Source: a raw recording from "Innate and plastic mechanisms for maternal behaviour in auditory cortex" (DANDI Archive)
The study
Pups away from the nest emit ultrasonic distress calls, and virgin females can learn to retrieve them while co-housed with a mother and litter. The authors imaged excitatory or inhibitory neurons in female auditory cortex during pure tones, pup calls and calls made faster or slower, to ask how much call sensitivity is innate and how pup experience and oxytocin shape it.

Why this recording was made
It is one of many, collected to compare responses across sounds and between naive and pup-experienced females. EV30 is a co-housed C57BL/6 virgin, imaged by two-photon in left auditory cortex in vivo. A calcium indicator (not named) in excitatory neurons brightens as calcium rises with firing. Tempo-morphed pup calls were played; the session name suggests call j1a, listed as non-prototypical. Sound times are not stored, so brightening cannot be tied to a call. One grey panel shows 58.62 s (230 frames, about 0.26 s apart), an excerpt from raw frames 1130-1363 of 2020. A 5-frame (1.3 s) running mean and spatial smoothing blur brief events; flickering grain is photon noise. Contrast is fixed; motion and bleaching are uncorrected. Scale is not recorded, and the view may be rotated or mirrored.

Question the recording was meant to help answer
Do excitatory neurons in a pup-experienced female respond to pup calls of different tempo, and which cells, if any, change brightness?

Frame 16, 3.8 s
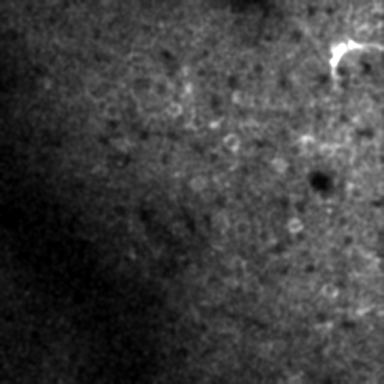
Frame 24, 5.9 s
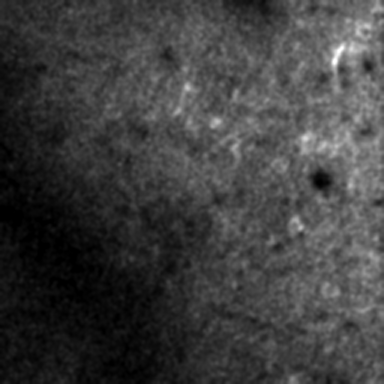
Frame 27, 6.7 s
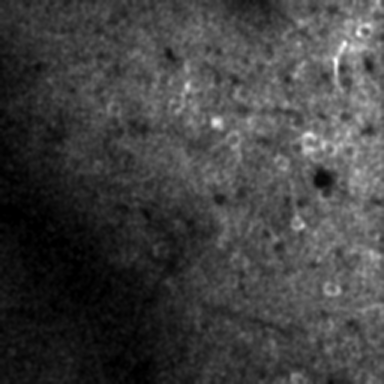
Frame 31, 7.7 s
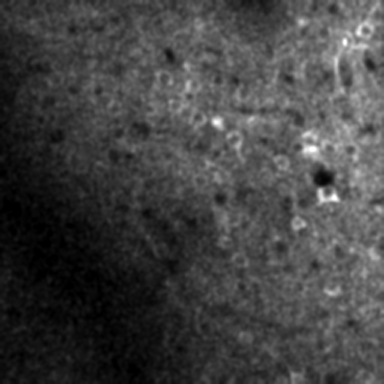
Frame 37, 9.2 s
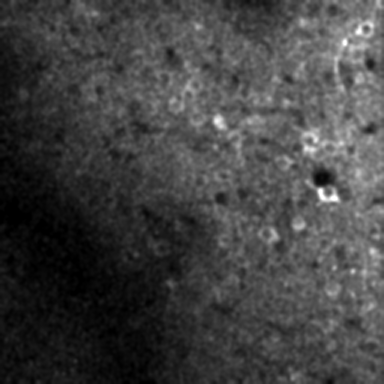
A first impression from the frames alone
The branching cell's arms light in different proportions in its three flares. Seen: near 3.3-3.8 s the shaft saturates and the side arm is lit out to the field edge, while the lower tail stays weak. At 29.9 s the lower arm saturates down to its foot and the side arm looks shorter. Near 53.5-55 s the shaft brightens most and both arms stay modest. The notes also put the lower arm's peak slightly after the shaft's near 30 s. Known: dendritic branches can admit calcium semi-independently. Inference: different branches may be recruited in each event, rather than one signal invading the whole tree. The last two flares fall in the steady phase, so comparing them is safest. The tissue began to shift during the first flare, and saturation hides true amplitudes.

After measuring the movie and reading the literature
One branching cell lights up in changing parts
In one minute of recording from mouse auditory cortex, a brightly labelled branching structure flared three times, and the far tip of its lower branch lit in only one of the three; whether it is a neuron, a glial cell or overlapping cells is not known, and uneven lighting of branches is already known in neurons and glia.

A brightly labelled branching structure near the right edge of the field flares three times in this minute. The first reader proposed that its arms light in different proportions each time, because branches are recruited separately.

What counts against that comes first. From baselines taken just before each flare, the second flare is the largest or joint largest everywhere. A single signal that reaches the tip of the lower arm only when strong could explain why that foot lit once. The foot lit in 1 of 3 flares here and in none of three events in two other movies of the mouse. Everything rests on one structure in one animal.

What holds is this. Using only pixels that never saturated, the foot rises by 285 units in the second flare against 16 and 3 in the others, with a noise of 12. The flares are not scaled copies of each other, although second against third is only marginal with local baselines. The comparison that a threshold explains least is first against third: the proximal lower arm is unchanged while both parts of the side arm fall, by two to five noise units depending on the baseline. I call that modest support for separate recruitment.

Focus does not easily explain the foot. A depth score from neighbouring texture matches across the three flares, registration was stable through the second, and the foot was equally visible before the first two. It was dimmer before the third, so that comparison is weaker. A local tilt is untestable in a single plane. The five-frame averaging smears timing but acts alike on all regions, and the foot signal spans about six raw frames rather than one glitch. The excerpt is a small part of 2020 frames and cannot give a rate.

The foot trails the proximal arm by about 0.9 s. This may be slow spread, or a late threshold crossing while the proximal signal builds. The reader's other details need correction: the side arm is not clearly shorter in the second flare, the lower arm is strong in the third, and only the foot lags.

The cell type is untested. Solid irregular form, curling between capillary-like dark spots, suggests an astrocyte at about 35%. Overlapping cells, favoured by a side-arm-only flare in another movie, and a neuron are nearly as likely. The record says excitatory neurons; the paper could not be opened.

Branch-specific events are published for pyramidal dendrites and astrocyte compartments. This is one further instance. A glial or vascular marker, a depth stack and the unaveraged recording would decide.

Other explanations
1. Overlapping cells (about 28%). For: the side-arm blob flares with flank and foot flat in rec_15980536, and in rec_15980538 it fills like an out-of-focus soma with its own process. Against: the side arm rises with the proximal arm in all 3 main-movie flares; the lower tail looks continuous with the shaft in some planes, so the foot is harder to assign elsewhere.

2. One neuron (about 27%), with branch-specific dendritic calcium, or one signal of varying size with a thresholded distal branch. For: excitatory labelling; branch events published in vivo (PMC6821494); B is the largest event from local baselines, so a threshold explains the foot in A against B and, less well, the weaker C. Against: a pure size effect does not give A to C, where the proximal arm holds and the side arms fall; a 0.9 s lag is too slow for a spike; no soma identified.

3. Focus, motion, saturation or processing (about 10%). For: real displacement at frames 28-50; saturated shaft; foot dimmer before C; proximal-arm baseline drifts. Against: matched depth scores, stable registration through B, unsaturated pixels give the same foot result, and the foot signal spans about 6 raw frames, not one. A local tilt at the foot cannot be tested in one plane.

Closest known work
Nearest opened: PMC6821494 (passages), soma and dendrite imaging in mouse motor cortex. Same: branch-specific and persistent events within one cell in vivo. Differs: identified pyramidal cells, about 15 Hz, most transients global.

PMC7758506 (passages): endfoot, soma and arbor calcium in awake mouse astrocytes; compartments vary by trial and appear independent. Differs: identified astrocytes, whisker stimulus.

PMC4632942 (passages): spot-like astrocyte domains with hotspots in somata and endfeet, visual cortex. Differs: astrocyte-specific indicator, visual stimuli.

PMC5524333 (passages): calcium waves along astrocyte processes; no speed found in the passages read, so the lag here was not compared with a published value.

PMC6974354 (passages): layer 5 tuft events mostly global, branch-specific ones rare and small.

PMC8979587 (passages): spikes fail to raise calcium in some sister branches; about ex vivo recordings, and a fixed branch property.

PMC9233502 (abstract only): auditory cortex tuft and basal dendrites differ after learning.

Left as new: only one more instance, in auditory cortex, in a structure of unknown type.

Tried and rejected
Withdrawn: that crossing rankings rule out any single signal. It leaned on the side arm being brighter in A than B, which vanishes with local baselines. Start-site ordering across flares: resampled ranges overlap zero for most region pairs. Foot lag in C (0.4-4.0 frames) unused, amplitude near noise; in A the foot has no measurable event. Shaft amplitude unusable (saturation). Event width against other cells: most sit at the averaging floor. Ring-size fit unreliable for two of six rings, so micrometres are not claimed. Raw-frame estimate by non-negative fitting is rough. First registration script failed and was rewritten.

